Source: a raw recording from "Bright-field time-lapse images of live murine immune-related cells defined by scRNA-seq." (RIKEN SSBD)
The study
The depositors filmed single live mouse cells, then isolated them with an automated cell picker and profiled them by single-cell RNA sequencing, which gave each cell its type. One set covers three cell lines (T cell, leukemia, hematopoietic progenitor); the other covers primary blood CD4+ T, CD8+ T and B cells.

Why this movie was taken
It is one of many recordings in a collection pairing label-free images with sequencing-defined types, and was not chosen for a particular event. This cell was assigned to the hematopoietic progenitor line; the lines were imaged as a mixture (inferred from the file name). Greyscale bright field, Nikon Ti2-E, 20x objective, one focal plane; brightness is optical contrast and depends on focus, not a reporter. 30 frames, 1 min apart, 0 to 29 min. The field is a 32 x 32 µm crop, enlarged 4x to 0.08 µm per pixel, with fixed contrast and no frames dropped or averaged. The crop appears re-centred on the cell in each frame (inferred), so travel cannot be read from position and neighbours may shift. Other cells in view are of unknown type. No treatment or control is recorded; medium, temperature and substrate are unknown.

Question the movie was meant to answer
No specific question is recorded; what do this cell's shape, outline, texture and contacts look like over 29 min, and do they change?

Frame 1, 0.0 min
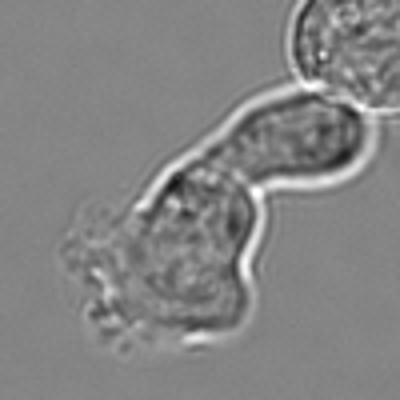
The subject is a living mouse cell from a hematopoietic progenitor line, polarised into a ruffling front and a smooth, extended rear. In migrating leukocytes and progenitors generally, Rac-driven branched actin pushes out a thin lamella at the front, while RhoA and myosin II contract the cortex behind it and gather the trailing cytoplasm into a uropod. Bright field labels none of these molecules, so their roles here are inferred from shape.

The front probably lies at the ragged, low-contrast margin farthest from the rounded neighbour, where thin folds and small projections suggest active ruffles. Behind it sits a granular body roughly 10 µm wide, presumably holding the nucleus, though no nuclear border is certain. A waist then leads to a smooth lobe about 7 µm wide with a strong refractive edge, as expected of a thick, rounded region lifted from the substrate. This lobe abuts the neighbour, but a still frame cannot tell adhesion from chance contact.

The curved boundary at the waist leaves open a second reading, two cells pressed together. If lobe and body deform as one, or cytoplasm passes between them, a single cell is favoured. With no treatment recorded, the movie follows spontaneous shape change and contact.

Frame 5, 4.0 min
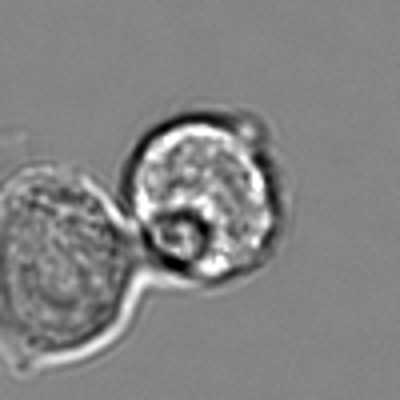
The polarised cell is drawing in its rear lobe while keeping hold of its neighbour. The lobe shortens from about 10 to 6 µm within two minutes, joined to the body by an open neck, as the body broadens; this favours one cell with a uropod-like rear over two pressed together. Myosin II contraction probably pushes cytoplasm forward. The ragged front does not last: a pointed process, then a blunt side lobe, precede a rounder body, so polarity is unstable.

The neighbour stays attached to the lobe as the pair reorients, making adhesion more likely than chance contact. By 3 min its contrast inverts, suggesting it has risen relative to the focal plane. At 4 min a ring about 5 µm wide appears inside its outline at the contact, probably the lobe tip overlapped by, or indenting, the neighbour; a vacuole or early engulfment cannot be excluded. The crop now centres on this neighbour, so which cell was sequenced is uncertain.

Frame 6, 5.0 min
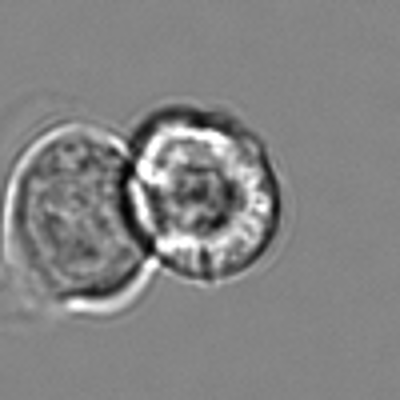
The polarised cell rounds up and closes against its neighbour, so the open neck between them passes out of sight and their outlines meet along a broad front. A continuous curved boundary about 9 µm long now separates them, and the cell's pointed far corner is drawn in. Cortical actomyosin contraction probably rounds the body and brings it up to the neighbour while adhesion holds the contact. Because the neighbour already overlapped the lobe in depth, this boundary may be partly two crossing outlines rather than true contact, and the neck need not be lost.

The ring inside the neighbour has become a central zone about 6 µm wide within a bright, radially streaked rim. The likeliest reading is still the lobe, lying over or under the neighbour and now nearer its middle. With no neck traceable to it, a nucleus or vacuole brought into view by rotation or a focus shift cannot be excluded, and engulfment is not shown. The streaks are probably membrane folds. The small bleb on the neighbour's free side flattens, suggesting its cortex is also active.

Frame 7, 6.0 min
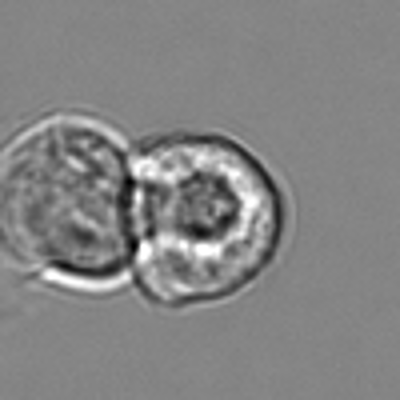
The polarised cell changes little while it stays pressed against its neighbour. It narrows by about 1 µm across, roughly a tenth of its width, its far end now runs out of view, and diagonal folds return over its body. Renewed protrusion at the far side is possible, but a real stretch is not shown. The contact stays about 9 µm long but straightens, as expected if tension across the junction has become more balanced; rotation of the pair could look the same.

Inside the neighbour, the central zone resolves into a rounded, dark-edged body about 5 µm wide, joined to the contact by a paler band nearly as broad. The band supports the reading of a lobe lying over, under or pressed into the neighbour, with its neck now faintly visible. A nucleus facing the contact is still possible, and engulfment remains unproven. The neighbour's radial streaks give way to granular cytoplasm, probably through relaxing surface folds or a focus shift.

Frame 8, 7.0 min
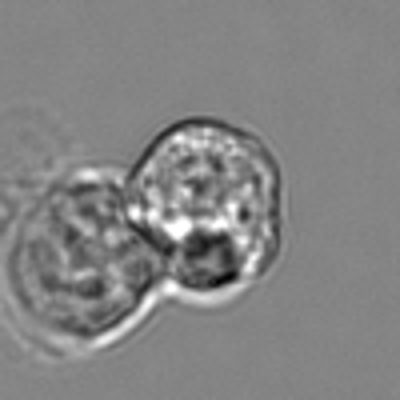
The polarised cell still carries a rear lobe, and the neighbour has shifted sideways over it, exposing the lobe at the edge of the pair. The dark rounded body, still about 5 µm wide, now reaches the free margin. An open neck roughly 3 µm wide joins it to the polarised cell, and the two share a continuous bright outer edge unlike the neighbour's dark rim. This strongly favours an overlapping lobe over a nucleus, vacuole or engulfed body, and suggests the neighbour had been hiding the neck.

The opposite rim contrast suggests the neighbour rides higher, perhaps perched on the lobe. Adhesion probably lets it pivot there without detaching, driven by lobe movement, its own cortical activity or passive drift.

The polarised cell body stays rounded, about 12 to 13 µm across. Faint folds beyond it could be a thin lamella or another out-of-focus cell.

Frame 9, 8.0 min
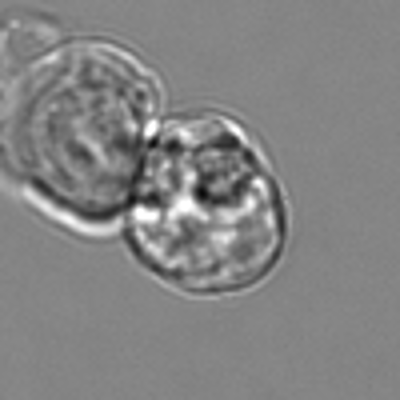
The neighbour swings across the polarised cell's probable rear lobe without letting go. At 7 min the dark rounded body lay at one flank of the neighbour; now a similar body, about 5 µm wide, lies near the opposite flank, while the line joining the two cells has turned by roughly 60 degrees. Turning the pair in the plane of view would not switch the flank, so the neighbour probably pivots around the lobe, its adhesion sites slipping or being remade; a roll of the whole pair about its long axis could also switch it. The neighbour's own cortical activity, lobe bending or passive drift could drive this.

A band about 4 µm broad still leads from the junction to the dark body, and the bright outer edge is again on that side, supporting an overlapping lobe. A dark boundary now crosses the base of the band, as crossing outlines would produce, so the neck can no longer be seen as open and a structure within the neighbour is not formally excluded.

The polarised cell body stays rounded, about 12 to 13 µm across. Nested curved folds at its far side and a small bulge near the junction suggest an active surface.

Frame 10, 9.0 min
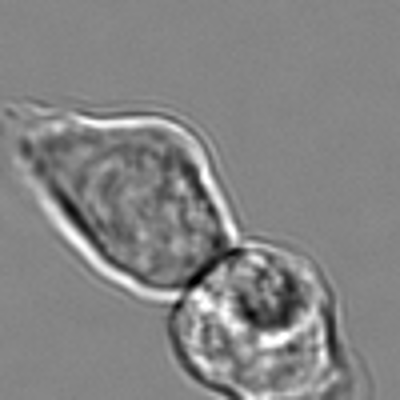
The polarised cell has stretched into a tapered form while still holding its neighbour. Its rounded flanks have straightened and converge on a ragged, narrow end opposite the contact, about 20 µm from the junction. Part of that end was out of view at 8 min, so how far it advanced in one minute is unknown. Actin-driven protrusion there, with cortical contraction along the flanks, is probable, but a narrow trailing tail would look similar. The small bulge near the junction is gone.

A continuous dark boundary, about 6 µm long and bowed into the polarised cell, now spans the contact. The dark body, still about 5 µm wide, lies inside the neighbour's outline behind a bright crescent, with no neck in view. An overlapping lobe remains the likeliest reading, because a body of the same size has been present in every frame since the lobe first passed out of sight at 4 min, and the neighbour's opposite focus could hide the neck. A nucleus, vacuole or internalised body cannot be excluded from this frame alone. The neighbour also has a bulge on its far side, either a protrusion or another cell.

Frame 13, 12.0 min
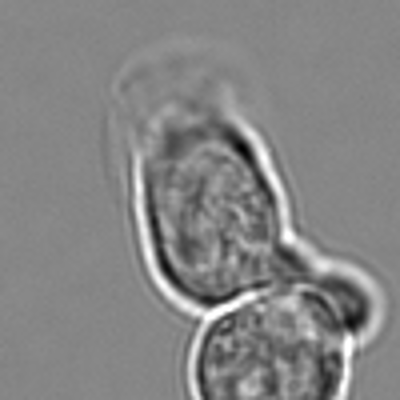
The polarised cell now shows both ends of its polarity: a rear lobe still gripping the neighbour and a thin, fan-shaped lamella at the opposite end. The dark body moves to the neighbour's flank by 10 min and projects beyond it as a rounded knob by 11 min. By 12 min an open neck roughly 3 µm wide joins it to the polarised cell under one continuous outer edge. This settles the dark body as the overlapping rear lobe and makes an internalised body very unlikely. The neighbour's rim contrast also flips to match its partner's by 11 min, as if it had slid off the lobe and settled to a similar height while staying attached.

The front changes within minutes: the body rounds at 10 min, tapers to a sharp spike at 11 min, then carries a faint fan about 6 µm long. Branched-actin protrusion probably spreads this sheet, though a lamella folded at 11 min could simply have opened.

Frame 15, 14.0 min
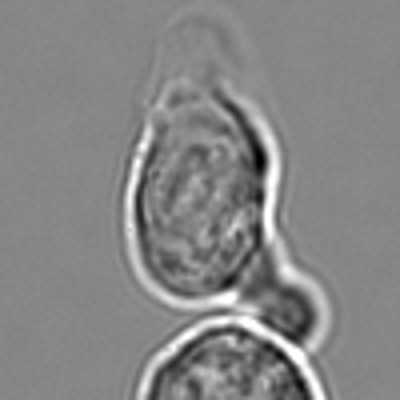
The polarised cell peels its body off the neighbour and stays tethered by its rear lobe alone. The body and neighbour still share a broad edge at 13 min, about 8 µm long. By 14 min each has its own convex bright rim there, while the lobe, about 4 µm wide, remains pressed against the neighbour and joined to the body by a clear neck. This makes the lobe firmly part of the polarised cell and suggests that adhesion is stronger there than along the body. Uropods of other leukocytes concentrate adhesion receptors such as CD44; whether this lobe does is unknown.

The front also reorganises. At 13 min the cell shortens and bends, with a blunt lobe on one side and a faint sheet on the other; by 14 min it elongates again behind a single axial fan about 6 µm long. Competing actin-rich fronts probably gave way to one, whose pull, with cortical tension, may have peeled the body free; a tilt of the pair could contribute.

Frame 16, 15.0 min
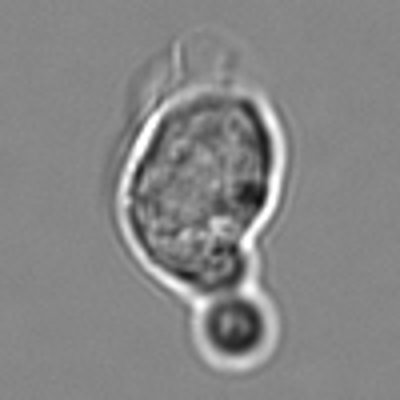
The polarised cell pulls clear of its neighbour and keeps its rear lobe. Its whole outline is now bordered by clear medium, with no neighbour in view and at least 2 µm free beyond the lobe tip, so the broad visible contact was lost within a minute. Forward pull from the lamella and rear contraction probably opened the gap, although the neighbour may have moved away or fluid drift may have helped. A single focal plane can miss a thin membrane tether, so complete release is not shown.

Freed from contact pressure, the lobe changes from a flattened flank tether into a nearly spherical knob at the rear, as expected when cortical tension rounds an unloaded lobe. No bright edge cuts across its roughly 4 µm wide base, favouring continuity with the body, though a tight constriction is possible. Granular cytoplasm now fills a shoulder beside it.

The lamella persists at the opposite end but is shorter, about 5 µm, with ridges and a thin extension along one flank, suggesting folding sheets. Polarity therefore outlasts the visible contact.

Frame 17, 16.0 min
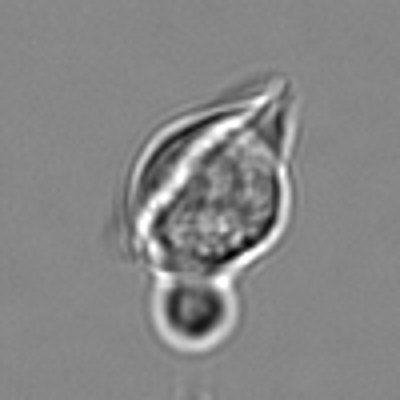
The polarised cell rebuilds its front as a sheet along one flank while its granular body compacts and its rear knob persists. The thin flank extension has become a smooth, crescent-shaped sheet about 14 µm long and 3 to 4 µm wide, set off from the body by a bright, beaded ridge. Granules are largely absent from it, as expected of a lamella whose dense actin network excludes organelles. Rac-driven branched actin probably spread it sideways, although the cell may have rolled to show an existing fold more fully, and a broad bleb could look similar. The axial fan narrows to a pointed, folded tip, so the front seems to redistribute rather than simply grow. The granular region shortens from about 16 to 13 µm, probably through cortical contraction or tilt.

Behind the cell, a pair of faint lines about 2 µm apart runs from just beyond the knob tip out of view, in line with the knob. They suggest a thin, out-of-focus tether or retraction fibres still trailing from the rear, so the separation may be incomplete; optical fringes from a cell just out of view are an alternative.

Pale cytoplasm crosses the knob's base without a dark boundary, strengthening continuity over tight constriction. The shoulder has smoothed away.

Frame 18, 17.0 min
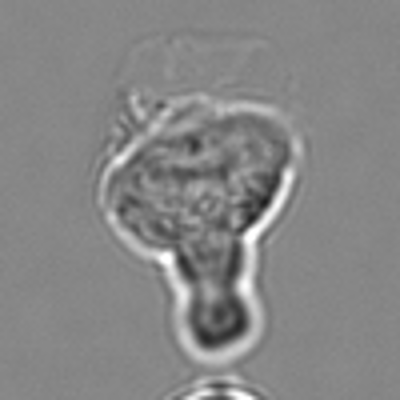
The polarised cell swaps its flank sheet for a broad, thin front and draws out its rear neck, restoring a clear front-to-rear axis. A very faint lamella about 14 µm wide and 5 to 6 µm deep now caps the body opposite the knob, replacing the pointed, folded tip, and ridges at one corner look like ruffles. Branched actin probably spread it against the substrate, though unfolding of the earlier tip could contribute. The crescent sheet and beaded ridge are gone, and granular cytoplasm reaches that flank in a body about 16 µm wide. The sheet may have retracted, rolled from view, or been a broad bleb that filled.

Behind, the knob is carried on a neck about 3 to 4 µm long whose textured cytoplasm runs in without a boundary, firmly supporting one cell. Forward pull with rear cortical tension probably stretched it.

A round cell now sits about 1 µm behind the knob, on the line marked by the faint strands at 16 min. It is probably the former neighbour, held by a thin tether or merely nearby.

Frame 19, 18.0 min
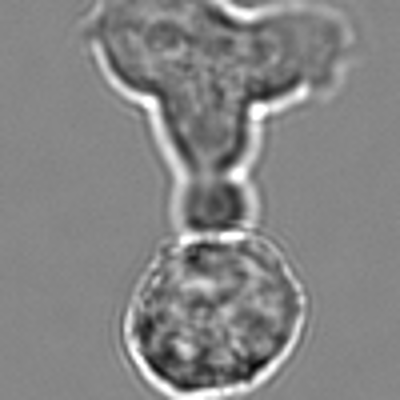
The polarised cell's rear knob is back in contact with a round cell, probably its former neighbour, while the body spreads sideways. The roughly 1 µm gap has closed to a flat junction about 5.5 µm wide, and the knob tip is blunted against it. Adhesion or simple pressing could flatten both surfaces. The speed and alignment of the return, together with the faint strands at 16 min, strengthen the idea of a thin tether, but fresh contact remains possible. The neighbour's granular interior is now in focus, so a height change may have helped.

The rear neck lengthens from about 3–4 to 6 µm, narrowing to a waist where pale cytoplasm still enters the knob. Forward traction against an anchored knob would stretch it this way, with actomyosin probably holding the waist.

A thinner, less textured side lobe with an irregular edge extends about 8 µm, separated from the rest of the body by a concave notch. This suggests competing protrusions again, although the remaining front is out of view.

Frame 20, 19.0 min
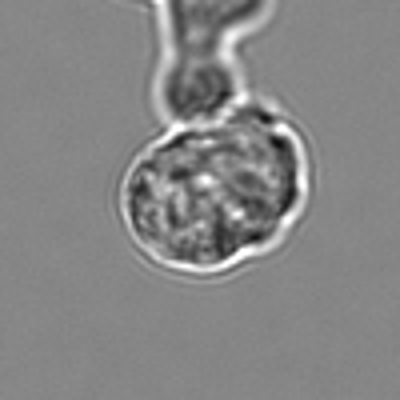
The neighbour now appears to shape the contact actively, cupping the polarised cell's rear knob while strain in the rear neck eases. The flat junction seen at 18 min becomes an oblique, concave seat about 6 µm long, with a low shoulder of the neighbour rising along one side of the knob. Local actin protrusion or a small bleb could build the shoulder, and adhesion may spread along the knob. Rolling of the neighbour, or overlap in depth, could look the same. Its far side also gains a shallow notch, consistent with an active cortex.

The knob rounds and widens slightly, from about 4.5 to 5 µm, while its waist stays as narrow as before, still without a dark boundary. The neck shortens, most clearly on one side, where the body flares almost directly from the waist. Reduced forward pull or contraction of the body toward its anchored rear probably shortens it. A second minute of contact favours adhesion over passing collision. The front is out of view.

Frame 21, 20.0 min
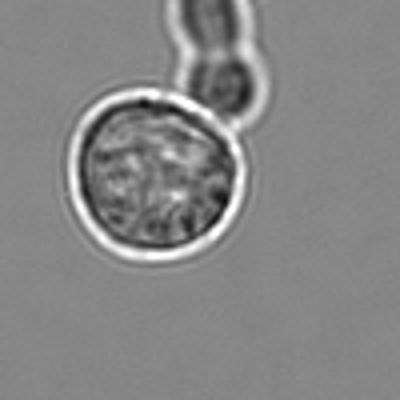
The neighbour gives up its cup and rounds almost completely, while the polarised cell keeps its knob attached and draws out its rear again. The shoulder beside the knob and the far-side notch are gone, leaving a nearly circular outline about 13 µm across. Cortical myosin tension probably smoothed the surface, although the thicker rim suggests a focus or height change that would also sharpen it. My 19 min idea of adhesion spreading up the knob is therefore weakened; the shoulder was more likely a brief ruffle or bleb.

The junction, still about 5 µm long, has swung roughly 50 degrees around the neighbour. The neighbour's interior pattern, so far as it can be matched, does not turn with it, so the knob probably slid along the surface rather than the neighbour rolling in plane; a tilt out of plane remains possible. The third minute of contact favours adhesion that can move.

Beyond the waist, the flared body is replaced by a straight neck about 4 µm wide running out of view, as renewed forward pull would produce; a turn of the body could look similar.

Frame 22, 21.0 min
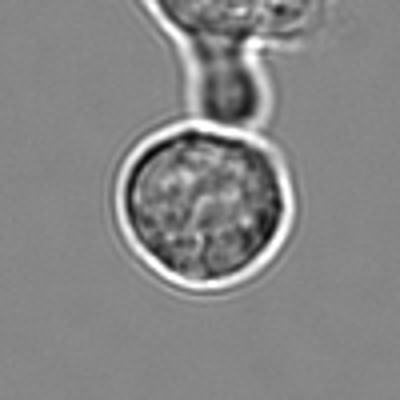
The polarised cell draws its body back toward its attached rear, reversing the stretch seen at 20 min. The straight neck ran out of view at least 9 µm from the junction, but granular cytoplasm now begins about 7 µm away, flaring abruptly from a waist about 3 µm wide. Reduced forward traction with cortical contraction probably brings the body back, though a turn of the body could contribute. A thin, low-contrast edge projects sideways from the flare, probably a lamella or folded ruffle, so protrusion may be shifting toward that flank.

The knob narrows from about 5 to 4 µm as the neighbour loses its near-circular outline. One shallow corner of the neighbour lies at the edge of the junction, as local adhesive pull would produce; another, away from it, suggests cortical activity too. The contact swings partly back, by roughly 25 degrees, and the neighbour's interior cannot be matched well enough to tell rolling from sliding. A fourth minute of contact through these shape changes strengthens adhesion.

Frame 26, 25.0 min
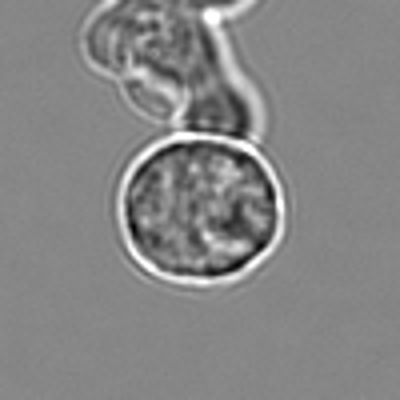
The polarised cell keeps a narrow-waisted rear bead for several minutes, then loses the waist, all while holding its neighbour. The bead is nearly spherical, about 5 µm wide, at 23 min and flattens into a dome on a junction about 5.5 µm wide at 24 min. Its waist narrows by less than half a micrometre from 21 to 24 min, so no strong new pinch is shown. By 25 min the notch has gone on the exposed flank and textured cytoplasm runs through a neck about 4 µm wide, so the knob was not severed; a flap covers the other flank. Relaxing actomyosin at the waist probably lets the body settle back toward the contact; tilt could exaggerate the change.

Protrusion changes flank. A thin, fine-edged fan at 23 min shrinks to a narrow projection, and by 25 min rounded lobes and a folded flap bulge on the opposite side, the flap almost reaching the neighbour. Competing actin-rich fronts are likely, though rolling could relocate one.

The neighbour, drawn toward the knob at 22 min, rounds again by 25 min, suggesting the pull has eased. Contact in every frame since 18 min further favours adhesion.

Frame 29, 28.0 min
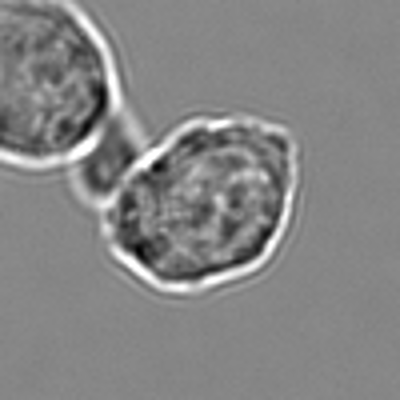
The polarised cell draws its rear out and then shortens it sharply, while the neighbour becomes the more visibly active partner. By 26 min the side lobes and flap have gone, so they were brief ruffles or blebs rather than an established front. The rear becomes a beaded stalk about 9 to 10 µm long and persists at 27 min, then shortens to about 4 µm by 28 min beside a smooth, rounded body. Cortical actomyosin probably pulls body and knob together. The body's bright rim now crosses much of the stalk's base; the body overlapping it or a tightening waist could explain this.

The neighbour loses its rounded shape at 26 min, stretching to about 16 by 12 µm with a shoulder beside the junction and a blunt far tip. It is rounder at 27 min, though its margin near the contact is ragged, then it elongates again to about 16 µm at 28 min with a far corner and nested ridges, probably actin-rich folds. Spontaneous polarisation is likely, though rolling could expose existing folds.

The contact swings roughly 60 degrees between 26 and 27 min and still holds, further favouring adhesion.

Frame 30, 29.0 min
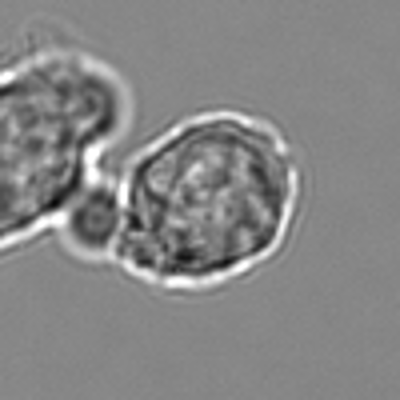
The polarised cell gathers its rear into a compact bead while its body puts out a new side lobe, and the contact holds to the end of the recording. The short stalk becomes a nearly spherical knob about 4 µm wide, set directly between body and neighbour, as expected if cortical actomyosin tension rounds it. The body's bright rim is interrupted at the knob's base, but a dark margin still runs across it, so tight constriction and overlap both remain possible; severing is not shown.

The body's smooth outline is replaced by a rounded, granule-containing lobe beside a sharp notch, with a faint ragged sheet beyond it. Local cortical weakening or protrusion is probable, though rolling could expose both.

The neighbour softens its far corner but stays elongated, about 16 by 12 µm, so the shape change of 28 min has lasted at least another minute. A ragged, granular corner sits beside the knob, while folds and a thin granule-poor margin line the opposite side, as in a cell that is beginning to polarise with its rear at the contact; two frames are too few to call this established. The contact swings about 25 degrees without breaking, supporting durable but mobile adhesion.

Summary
A migrating blood-lineage cell moves by pushing out an actin-rich front while myosin contracts its rear. These molecular roles are inferred, because nothing here is labelled. The polarised cell starts with a ruffling front and a smooth rear lobe touching a neighbour (0 min). It shortens the lobe by 4 min, then alternately rounds and stretches while staying attached. The neighbour overlaps the lobe from 4 to 10 min and the lobe emerges as a rounded knob at its flank at 10 to 11 min, so the dark body seen inside the neighbour was almost certainly this lobe and not something engulfed. A thin lamella spreads at 12 min, and the body peels away while the lobe holds on (14 min). At 15 min the broad contact is gone, leaving a knob-like rear and a folded front. Faint paired lines trail from the knob at 16 min, and a round cell, probably the same neighbour, lies behind it at 17 min and touches it from 18 min to the end. During this contact the rear stretches (20 min), keeps a narrow-waisted bead and then loses the waist (21 to 25 min), elongates (26 to 27 min), and compacts into a 4 µm bead (29 min). The neighbour elongates at 26 min, is rounder at 27 min, and is elongated again at 28 and 29 min, about 16 by 12 µm.

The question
The movie answers the question partly. Shape, outline, texture and contacts all change within minutes. The outline goes from elongated (0 min) to compact with a knob (15 min) to side-lobed (29 min). Texture separates a granular body from thin, granule-poor fronts (12, 16 and 17 min), but the neighbour's changes between 4 and 12 min mix biology with height and focus. Contact is present at 0 and 29 min, the broad contact is absent at 15 to 17 min, and contact is continuous from 18 min. Two limits matter. The crop centres on different cells (polarised cell at 15 to 17 min, neighbour at 4 min and from 21 to 29 min), so the sequenced cell is uncertain, and the polarised cell's front is often out of view.

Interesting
1. The rear knob is the preferred contact site. It holds at 14 min after the body peels away, and again from 18 to 29 min. It may be a uropod enriched in adhesion receptors: cultivated human CD34+ cells carry CD44 in their uropods and sometimes cluster through them (PMC2794375). An isolated cell in another recording of this line carries a similar small knob, often opposite its pointed or ruffled end, so a neighbour is probably not needed to form one. Confidence is moderate. Live labelling of CD44 or PSGL-1, plus blocking antibodies, would test this.

2. The apparent release and return (15 to 18 min) could reflect a thin membrane tether, fresh re-adhesion, or a different neighbour. The faint lines behind the knob at 16 min, on the axis where the round cell then appears, favour a tether, though optical fringes could mimic one. A bridge left from cell division is a more speculative option. Confidence is low to moderate. Membrane dye with fast three-dimensional imaging, a wider uncropped field and a midbody marker would separate them.

3. The rear lengthens and shortens repeatedly without proven severing, while its waist stays nearly constant from 18 to 24 min and opens modestly, by about 1 µm, by 26 min. This suggests a waist held by steady cortical tension that can relax. Confidence is moderate for the shape changes and low for the mechanism. Myosin II reporters with blebbistatin or ROCK inhibition would test it, and photoactivated cytoplasmic GFP would show whether body and knob stay connected at 29 min.

